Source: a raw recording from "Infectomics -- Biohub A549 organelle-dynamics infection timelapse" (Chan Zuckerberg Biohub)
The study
The archive films live A549 human lung adenocarcinoma cells carrying fluorescent reporters in 3D over time, on a microscope combining label-free and light-sheet fluorescence imaging. With this marker there are three conditions, 81 fields each: uninfected control (well B2), Dengue virus at MOI 5 (B3) and Zika virus at MOI 5 (B4). Fields of one well can overlap and are not independent replicates.

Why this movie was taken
It is one of many fields collected to record cell and organelle dynamics with and without infection; it was not chosen for what it shows. These cells received Zika virus at MOI 5. Left panel: fluorescence, green = CAAX-mScarlet (plasma membrane), magenta = H2B-IFP (nucleus). Right panel: label-free phase of the same field, one plane. No channel reports which cells are infected. There are 11 frames, 120 min apart, from 5 h to 25 h after infection (taking the archive's 'hours post perturbation' as the first frame); 0.260 µm per pixel. Fluorescence is a projection that may not span the cells' whole depth, shown with gamma 0.7 and fixed contrast; the brightest parts can saturate. Bleaching, drift and focus are uncorrected.

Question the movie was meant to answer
How do the shape, membrane, nuclei and number of cells in a Zika-exposed field change, if at all, between 5 h and 25 h after infection?

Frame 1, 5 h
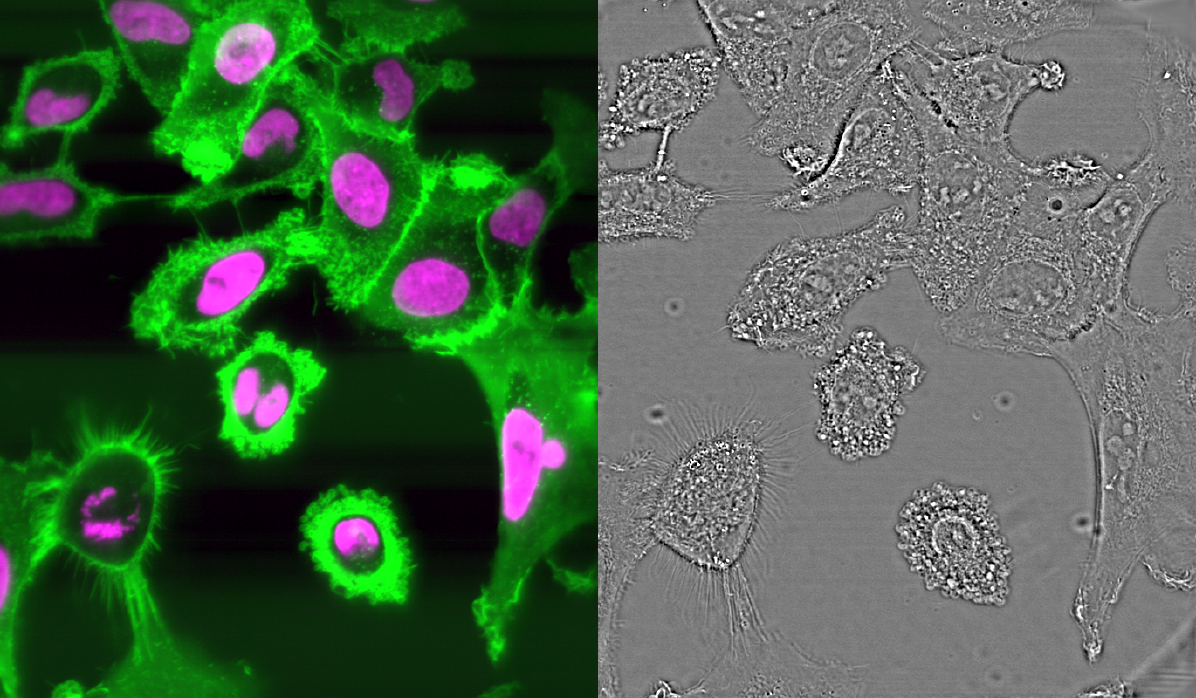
These are A549 cells, an adherent lung carcinoma line that spreads, crawls, touches its neighbours and divides. The lipid-anchored CAAX reporter marks the plasma membrane, including its ruffles and filopodia, and H2B-IFP marks chromatin. In other work, Zika enters by endocytosis and copies its RNA on remodelled ER beside the nucleus. New virions usually appear from about half a day, and visible damage such as vacuoles, rounding and death often comes later. The movie therefore asks whether an exposed population keeps its shape, adhesion and division as replication should be building up.

At 5 h most cells look alive and attached. The upper cells form a loose, flat group joined along membrane-rich contacts. One rounded cell at lower left is in mitosis: its chromatin is condensed into irregular clumps, probably prometaphase, while retraction fibres hold it to the substrate. Two isolated compact cells have densely ruffled or blebbed edges; one holds two nuclei or a deeply lobed one, perhaps after recent or failed division. The elongated cell at right has a chromatin bud on its nucleus. In at least two upper cells the nucleus bends around a zone that lacks both CAAX and H2B and looks granular in phase, probably packed perinuclear organelles. Such irregularities are common in cancer lines, so they are a baseline here, not evidence of infection.

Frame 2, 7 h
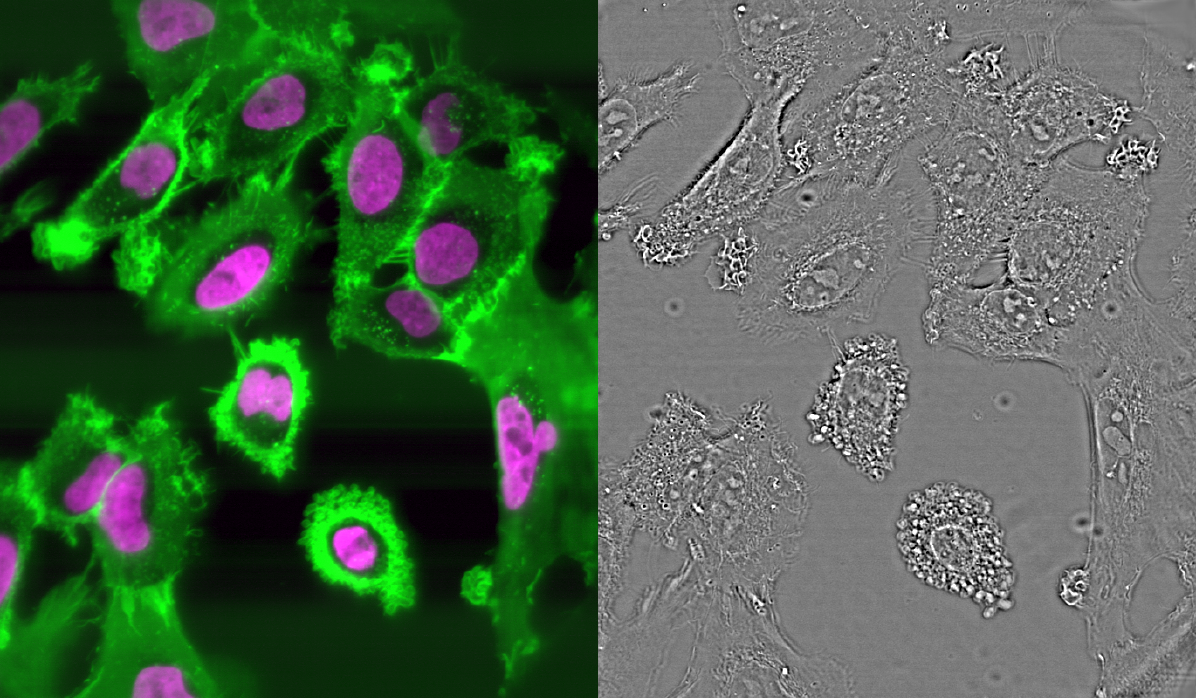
The mitotic cell has finished dividing: its clumped chromatin is now two interphase-like nuclei, separated by a thin CAAX-marked boundary where the daughters' membranes meet. Both daughters have flattened and spread again, so this exposed cell passed chromosome segregation, furrowing and re-adhesion within two hours. That argues against an early mitotic block here, though we cannot tell whether it was infected.

The bright-nucleus cell above the compact cells has traded its dense surface ruffles for a broad, thin lamella, probably as actin-driven spreading and adhesion drew membrane folds flat. Its upper neighbours crawl and rearrange their contacts, with ruffle clusters at several edges. The two compact cells stay alive but poorly spread and still blebbed or ruffled. In one, the nuclear lobes now abut or overlap without division, leaving binucleate versus lobed unresolved. The chromatin bud on the right-hand nucleus persists. No cell clearly dies, so Zika damage is not evident yet.

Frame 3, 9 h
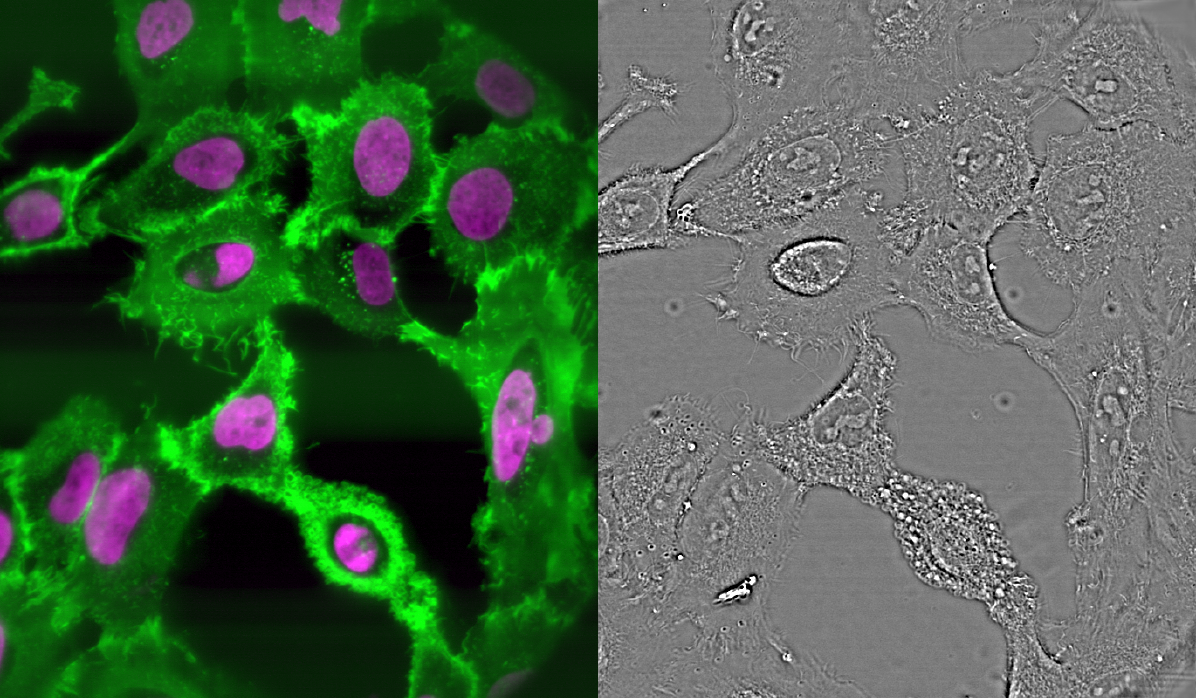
One spread cell now shows a strongly one-sided nucleus. In the bright-nucleus cell, H2B-marked chromatin, which filled the oval nuclear region at 7 h, is drawn to one side with a small remnant opposite. Phase gives the oval a sharp, refractile rim and a granular interior. The oval is therefore probably a thick mound made of the nucleus and packed perinuclear organelles pressing into it, like the marker-free zones beside some upper nuclei at 5 h. Early chromatin collapse is an alternative, and a clear fluid vacuole fits the granules less well. One cell of unknown infection status cannot show a Zika effect. The cell remains spread, with filopodia and curled membrane fibres, so it is not yet clearly dead.

The two compact cells are recovering adhesion: the upper extends processes toward its neighbours, and the lower, still blebbed, elongates and touches it. The upper nucleus now looks like one indented body, favouring lobed over binucleate. The daughters stay flat, the nuclear bud persists, and CAAX-positive puncta, probably endomembrane vesicles, cluster beside one dim nucleus.

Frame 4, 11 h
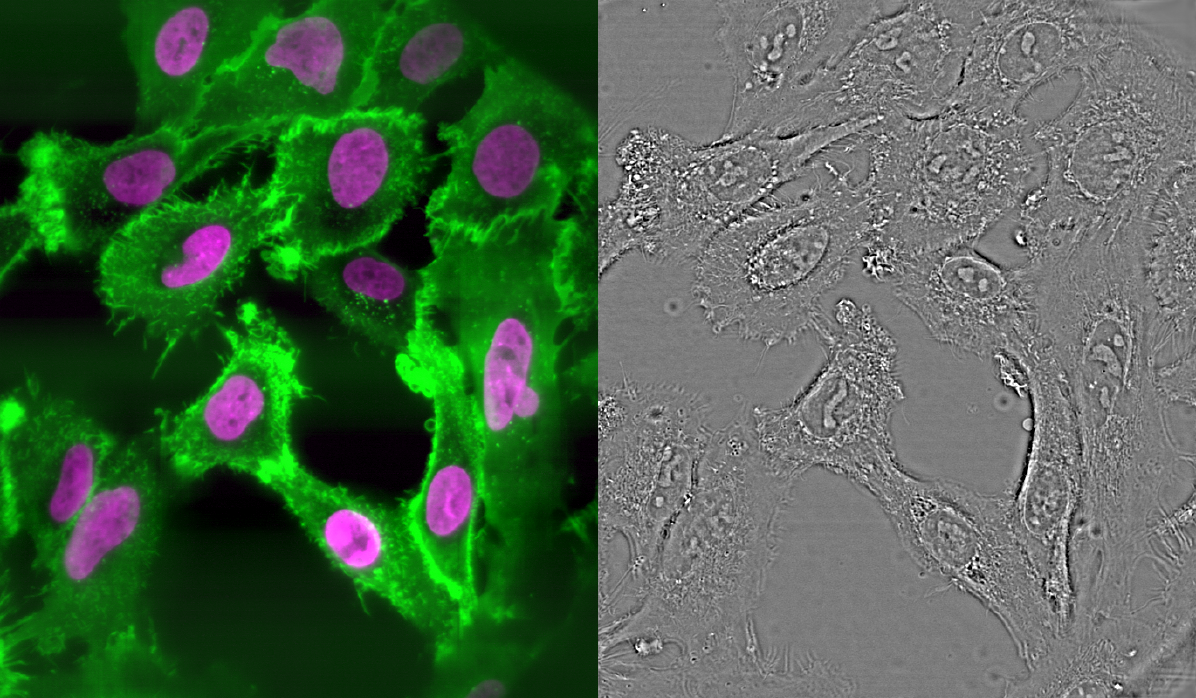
The cells are mostly recovering adhesion and migrating rather than deteriorating. In the cell with the one-sided nucleus, H2B-marked chromatin again fills most of the oval, leaving a notch on one side, and the phase rim is less refractile. That partial reversal weakens the idea of chromatin collapse; transient local pressure on a soft nucleus, perhaps from organelles packed beside it, fits better, though its cause remains unknown.

The lower compact cell has lost most of its dense surface blebs and stretched into a flatter spindle, probably as new adhesions and cortical tension drew its folded membrane out. Vesicle-like granules remain beside its nucleus. The upper compact cell's nucleus has become a smoother oval, further supporting one deformable nucleus.

An elongated cell now lies along the right-hand cell, with a ruffled end; it probably crawled in from below, so its arrival is not evidence of proliferation. The chromatin bud and perinuclear CAAX puncta persist, and no death is evident.

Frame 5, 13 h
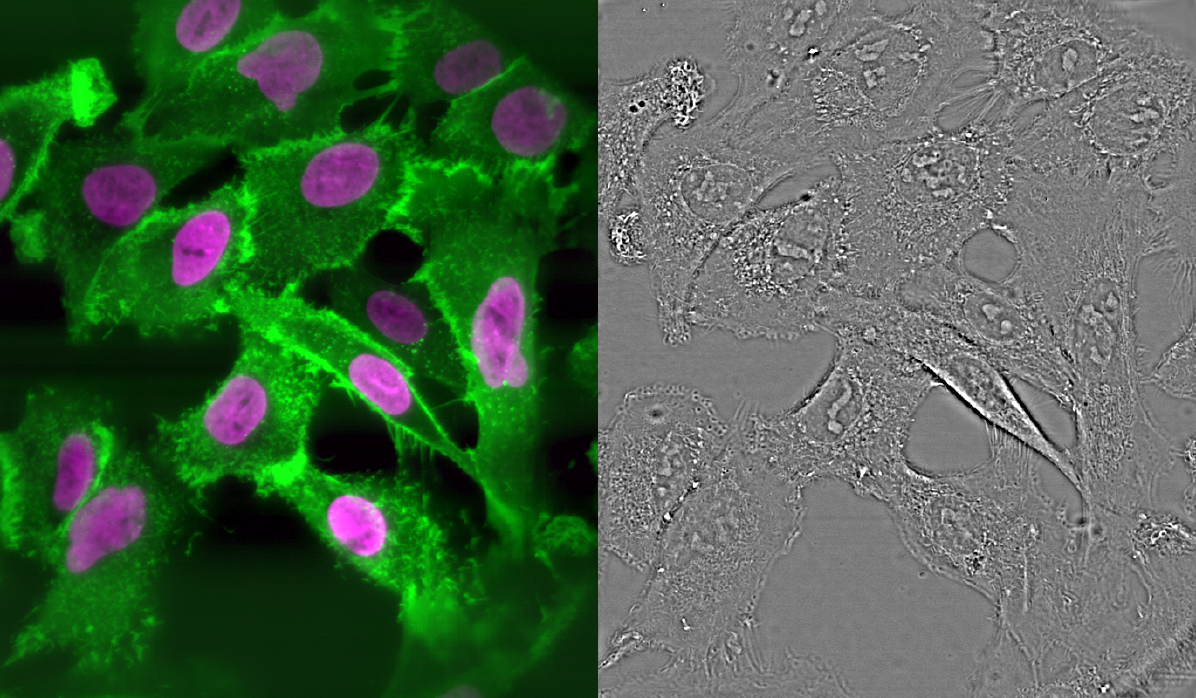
The elongated cell is crawling rapidly through its neighbours, so motility and adhesion remain strong at 13 h. Its nucleus has moved about two nuclear lengths away from the right-hand cell's side. The ruffled end seen at 11 h was probably its front, now spread onto the upper compact cell and its neighbours. The body is a taut spindle, with a thin tail and retraction fibres where adhesions have not yet released.

The notched nucleus is now a full oval with no sharp phase rim, further weakening irreversible chromatin collapse. Granules crowd around it, perhaps endosomes or lysosomes, but they do not identify infection. Both formerly compact cells continue to flatten, and the lower has opened a broad lamella. Spreading neighbours have narrowed a gap to a smooth, round hole without CAAX signal, probably cell-free substrate rather than a vacuole. Another cell enters at left with a ruffled tip. The chromatin bud persists; I see no mitosis or death.

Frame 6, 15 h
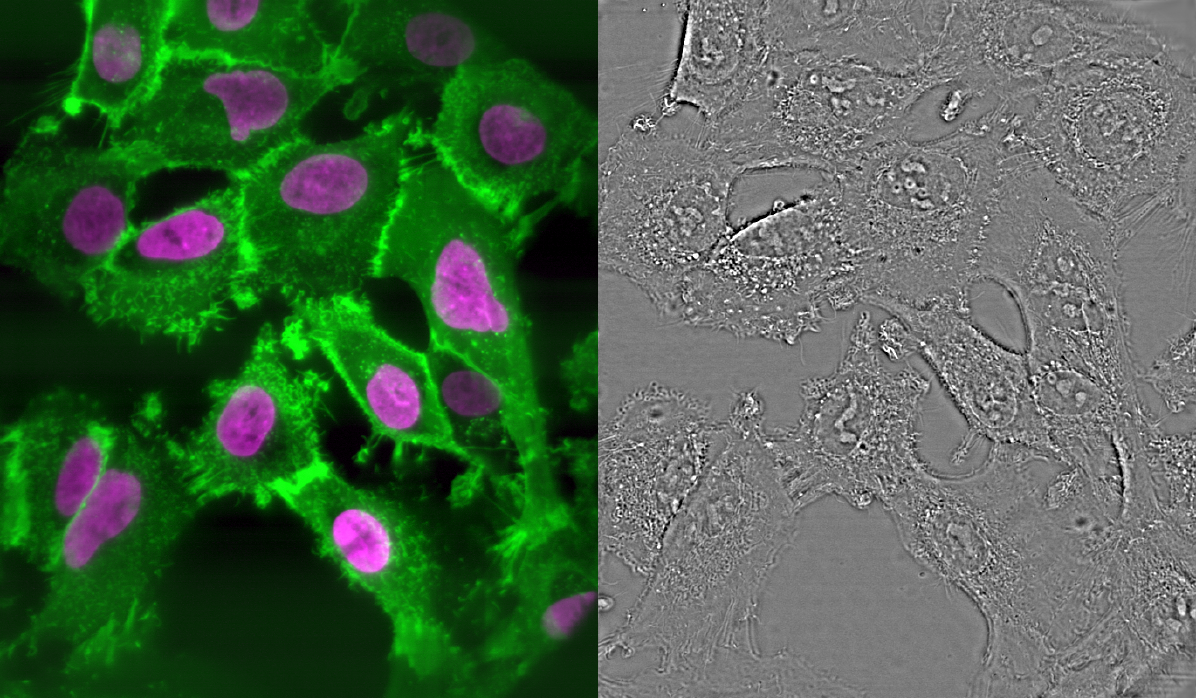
The crawling cell has released its long tail, shortened and widened into a polygon, while its nucleus barely advanced. Myosin-driven contraction probably broke the rear adhesions, and CAAX-marked retraction fibres with curled remnants remain beside it. Its front still ruffles but has parted from the bright-nucleus cell and the upper compact cell. This fits contact-triggered withdrawal, although a pause after tail release could look similar. Meanwhile the dim-nucleus cell slid past it and now lies between it and the right-hand cell. The hole changed shape as these borders moved, supporting a gap between cells rather than a vacuole.

The cell entering at left has probably crawled to the top of the group, its trailing tip still tethered by fibres. The bright-nucleus cell has pulled back from its upper neighbour, rotating its nucleus, while the compact pair keeps a dense membrane contact. The chromatin bud persists. Cells remain adherent and motile, with no mitosis or death, so at 15 h the change is rearrangement, not clear cytopathic damage.

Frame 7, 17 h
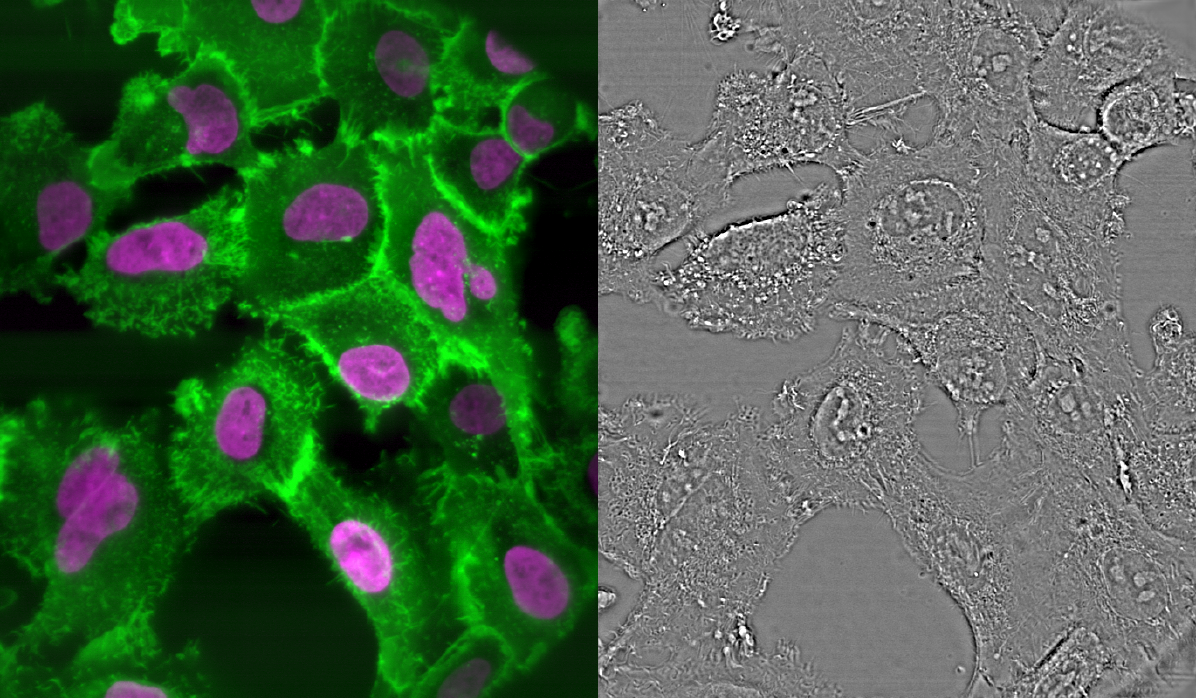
The crawling cell has turned from migration to spreading and junction building. Its membrane has advanced over the smooth hole and met the large cell above, forming a continuous CAAX-marked border, while its nucleus rotated. The hole's closure confirms that it was a gap between cells.

The right-hand nucleus has changed more: its chromatin bud is now a small body beside the main nucleus, perhaps on a thin neck. It may be a micronucleus or a stretched bleb; fragile envelopes are common in cancer lines, so this does not identify infection.

The daughters' dividing membrane is no longer visible and their nuclei overlap. Either one has slid over the other, or incomplete abscission or fusion has joined them. At upper right, two small rounded cells now abut where one large cell lay, probably after an unseen division, though one has an indented nucleus and entry from outside is possible. The bright-nucleus cell has lost its left contact and remains granular, but I see no clear death.

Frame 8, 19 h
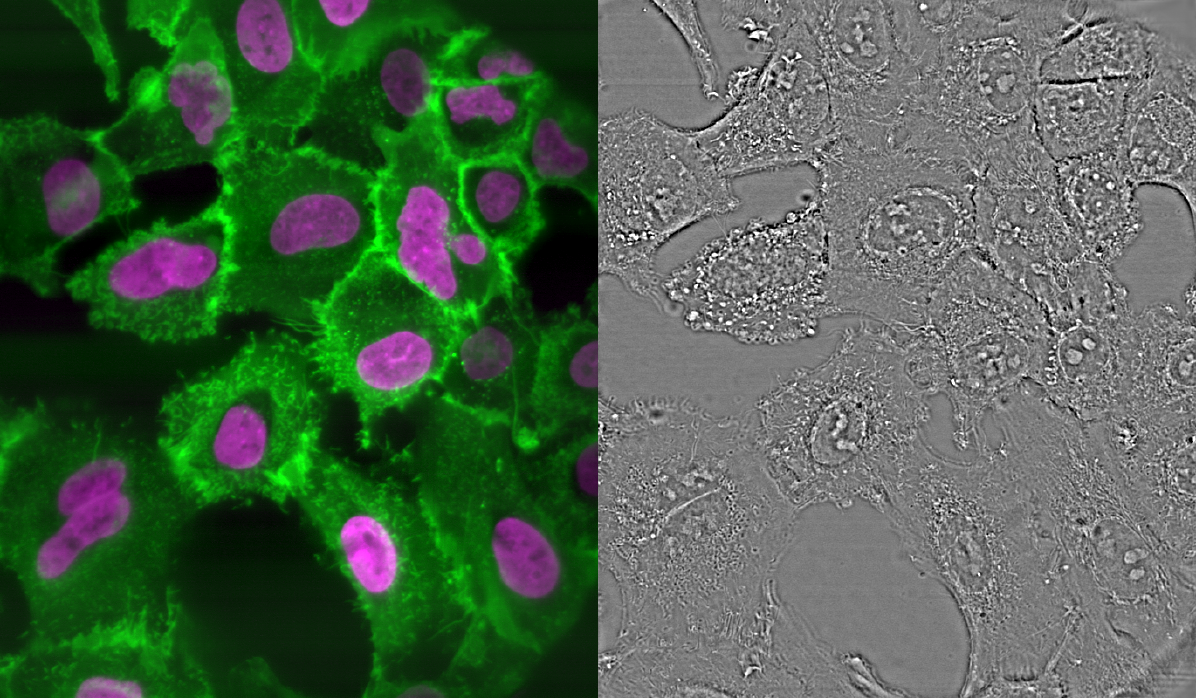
The cells are packing into a tighter, more continuous sheet, so contact building still dominates over damage. About 22 nuclei are now at least partly in the field, against about 15 at 5 h, from entry as well as division. The crawling cell has widened while its nucleus shifted only about 6 µm, with thicker CAAX-marked borders shared with its neighbours. The right-hand cell has withdrawn its long lower tail, leaving fibres and a membrane knob, and its wrinkled nucleus is now pressed to that border, probably by crowding. Its small chromatin body persists alongside.

The bright-nucleus cell has rejoined the large cell, but its oval nucleus is now creased into two overlapping lobes amid dense granules. This second deformation favours a soft nucleus pushed by its surroundings, without identifying infection. In the upper of the two formerly compact cells, a CAAX-poor zone with granules in phase now borders the nucleus.

The daughters' nuclei are again distinct, and a fine phase line lies between them. That fits overlapping cells somewhat better than fusion, though no CAAX boundary has returned. At upper right, the rounded cell has flattened and a straight border has formed; an extra nucleus may reflect entry or unseen division. I see no clear death.

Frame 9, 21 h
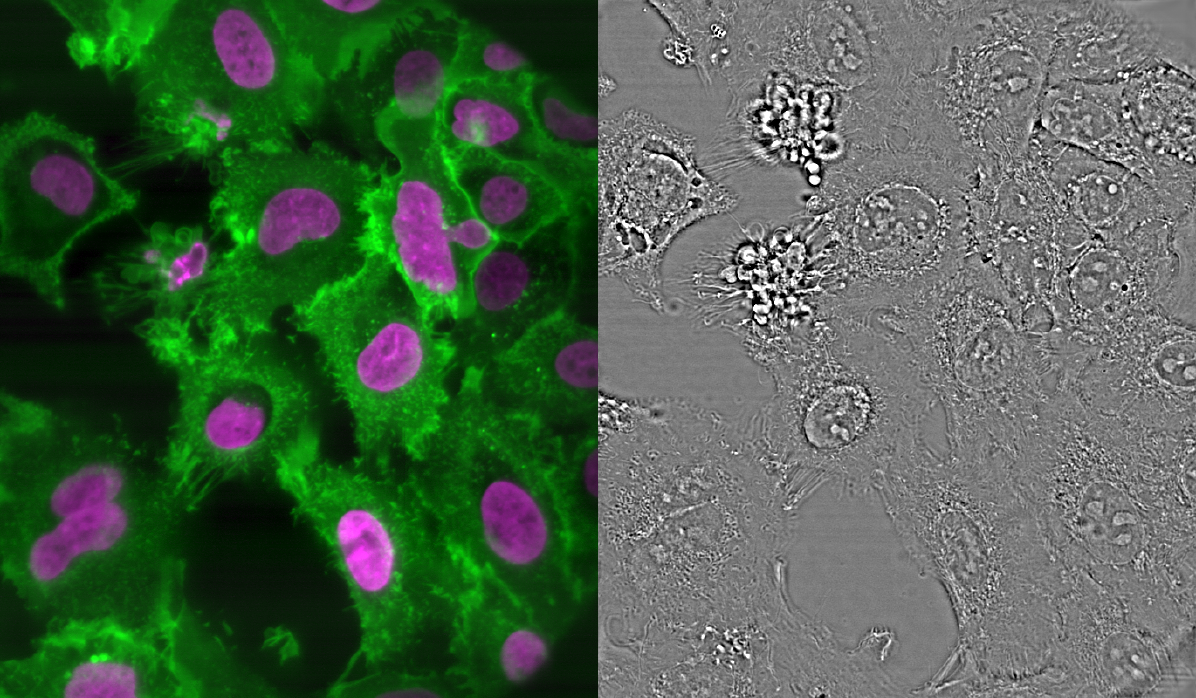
Two neighbouring cells have died, the first clear deaths in this field. The granular bright-nucleus cell and the cell above it have shrunk into clusters of refractile blebs, while CAAX-marked retraction fibres still tie them to the substrate. Their H2B-marked chromatin is now small, bright, condensed clumps. Together these fit apoptosis, in which caspases probably drive cortical contraction and chromatin collapse. Zika can trigger this in other work, but without an infection reporter the cause stays open.

The bright-nucleus cell's recovery at 11 h therefore did not last, though its earlier nuclear distortion need not have led to its death. Just below, the upper of the two formerly compact cells survives, and the marker-free zone beside its nucleus has become a clear crescent with a sharp phase rim. The zone is granular in phase, which suggests packed organelles pressing on the nucleus, as beside some nuclei at 5 h, more than early injury or a fluid vacuole. The large cell's nucleus has also become more indented.

The right-hand nucleus's small body is visibly joined by a neck, favouring a stretched bud over a separate micronucleus. Most other cells remain spread and in contact.

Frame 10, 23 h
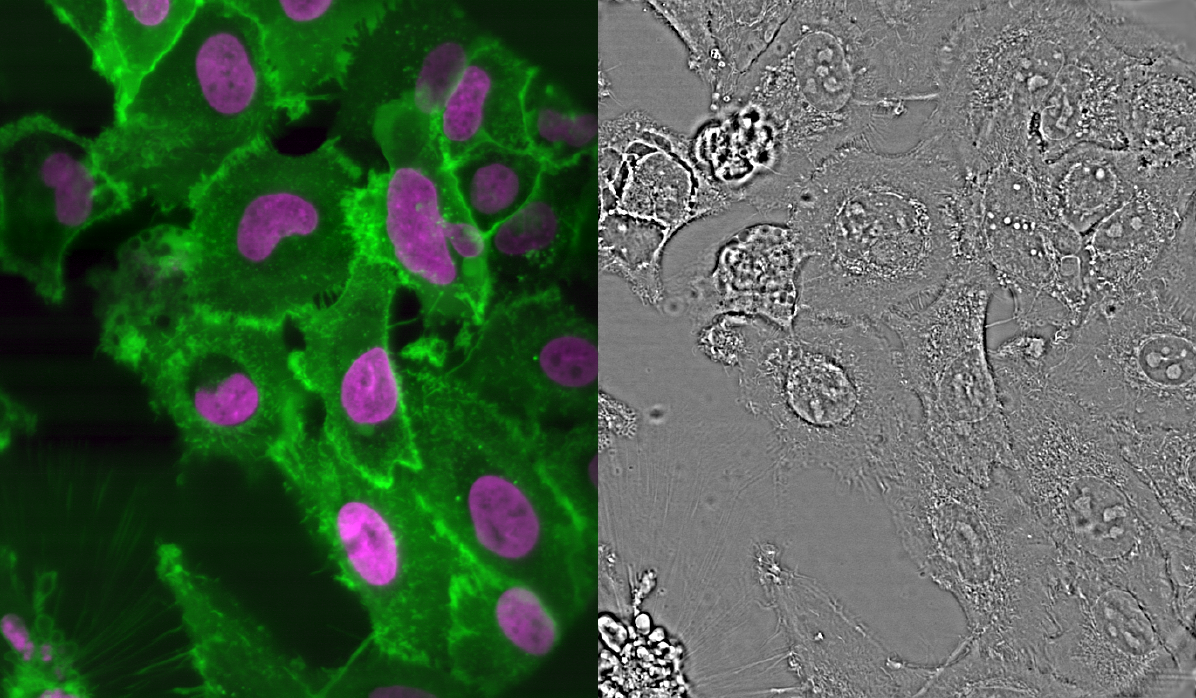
Death has spread to the lower left. The broad area held by the two overlapping daughters is now bare, and the neighbouring cell at the bottom edge no longer shows its spread body. Long CAAX-marked retraction fibres point back to a cluster of refractile blebs containing small chromatin pieces. This fits further apoptotic collapse, taking one or both daughters and perhaps that neighbour, although the field edge cuts it off. The two earlier corpses have lost nearly all H2B signal and much of their CAAX signal. One is a tight refractile ball, the other a flatter granular mass, so their membranes have probably ruptured after apoptosis, though moving out of the projection could also dim them.

The cell with the crescent stays spread and has a thick membrane border with the large cell above. Its marker-free zone has grown to about 100 µm², from about 70 at 21 h, and chromatin curves around it, favouring pressure from a perinuclear mass over chromatin collapse. The large cell's indented nucleus persists, and the left-hand cell's has become lobed beside strongly refractile rims. In other work on infected A549 cells, Zika replication vesicles cluster on one side of the nucleus (PMC13288479), but these shapes do not prove infection.

